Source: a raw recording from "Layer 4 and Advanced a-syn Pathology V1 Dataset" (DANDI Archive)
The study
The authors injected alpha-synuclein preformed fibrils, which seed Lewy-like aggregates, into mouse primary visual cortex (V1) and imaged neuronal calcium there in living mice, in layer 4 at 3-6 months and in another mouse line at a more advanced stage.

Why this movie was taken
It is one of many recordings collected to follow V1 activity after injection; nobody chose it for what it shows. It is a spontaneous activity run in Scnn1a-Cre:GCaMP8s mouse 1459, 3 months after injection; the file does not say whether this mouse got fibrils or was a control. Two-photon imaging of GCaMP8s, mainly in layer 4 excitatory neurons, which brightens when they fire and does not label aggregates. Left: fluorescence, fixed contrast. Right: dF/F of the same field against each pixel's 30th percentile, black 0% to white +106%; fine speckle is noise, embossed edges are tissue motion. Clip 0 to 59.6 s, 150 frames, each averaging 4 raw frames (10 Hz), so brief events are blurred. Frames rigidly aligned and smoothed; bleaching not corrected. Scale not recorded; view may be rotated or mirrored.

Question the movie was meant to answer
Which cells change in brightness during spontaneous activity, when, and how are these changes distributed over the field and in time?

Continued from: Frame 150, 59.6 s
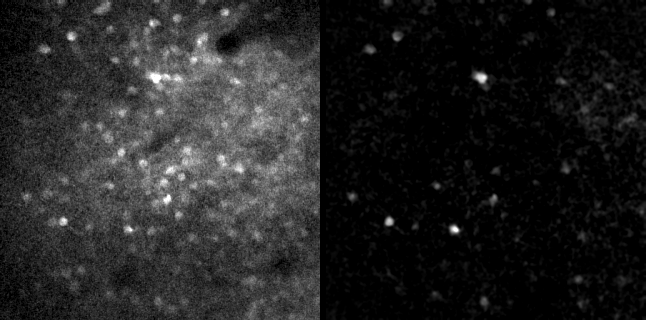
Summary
Layer 4 excitatory neurons exchange excitation locally and receive thalamic input, so some fire even without a stimulus. Spikes admit calcium, which GCaMP8s reports in the soma; neuropil pools signal from many labelled neurites. Throughout this minute a few neurons held most of the signal while most stayed quiet, and the same cells often returned. At 0-2.8 s several neurons beside the large vessel were active with staggered rises and falls, inside a weak field-wide lift. Two of them then traded the group's lead: one at about 2.4-4 s and 14-26 s, the other at about 6-10 s, 27-33 s and from about 57 s to the end. The lone cell far from the group was also bright at the start, near 8 s and at 26-36 s. The mid-field soma jumped at 25.6 s. Near 28.8 s the whole field dimmed and had largely recovered within a second. Tissue shifts near 4.0, 33.6-34.0 and 38.0 s, and drift after them, changed which somata were in view. From about 38 to 54 s the group showed little while others brightened, including two touching neurons at 39.2 and 44.4 s.

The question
The movie answers this partly. Individual cells clearly brighten at different times: scattered somata plus the vessel-side group at 0.0 s, a partly returning set at 6.0 s, one dominant group neuron at 24.8 s, touching neurons away from the group at 44.4 s, and three well-separated bright cells at 59.6 s. Changes last from under a second to about 12 s and occur across the field. I saw no field-wide burst of somatic firing, but neuropil rose by about a tenth up to 1.6 s and again up to 24.8 s, and the dimming near 28.8 s was shared by somata and neuropil. Its cause is unknown; it kept the arrangement of somata, so less collected light or quieter neuropil are both possible, and a depth shift is unlikely. Depth drift is the main limit. Most cells raised at 5-27 s were near zero at 40-52 s, so silence then cannot be told from leaving the plane. Averaging blurs brief events, saturation hides some peaks, and unknown treatment prevents any conclusion about pathology.

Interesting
First, one neuron held high calcium from about 14 to 26 s without its neighbours following. It then lost about a third of its signal in 0.4 s, though it reached baseline only after some 2-3 s, overlapping the field-wide dimming. The quick first step favours prolonged spiking over slow clearance, with moderate to low confidence because saturation and a smear at 26.0 s blur it; whether the cell is unusually excitable is a guess. Targeted electrical recording during imaging, and repeat sessions, would test this.

Second, the touching neurons brightened together at 39.2 and 44.4 s but separated by 46.8 s. Shared input with separate spike trains is possible; confidence is low to moderate because optical crosstalk and refocusing remain. Faster volumetric imaging with crosstalk correction, then paired recording, could distinguish these.

Third, two neighbours in the vessel-side group alternated as its leader, one replacing the other several times. Mutual inhibition through interneurons, switching input, chance, or depth drift favouring each in turn could explain this. I am confident that they are the same two cells, but not of any interaction. Longer volumetric recordings with correlations tested against time-shifted traces, then single-cell optogenetic stimulation, could test it.

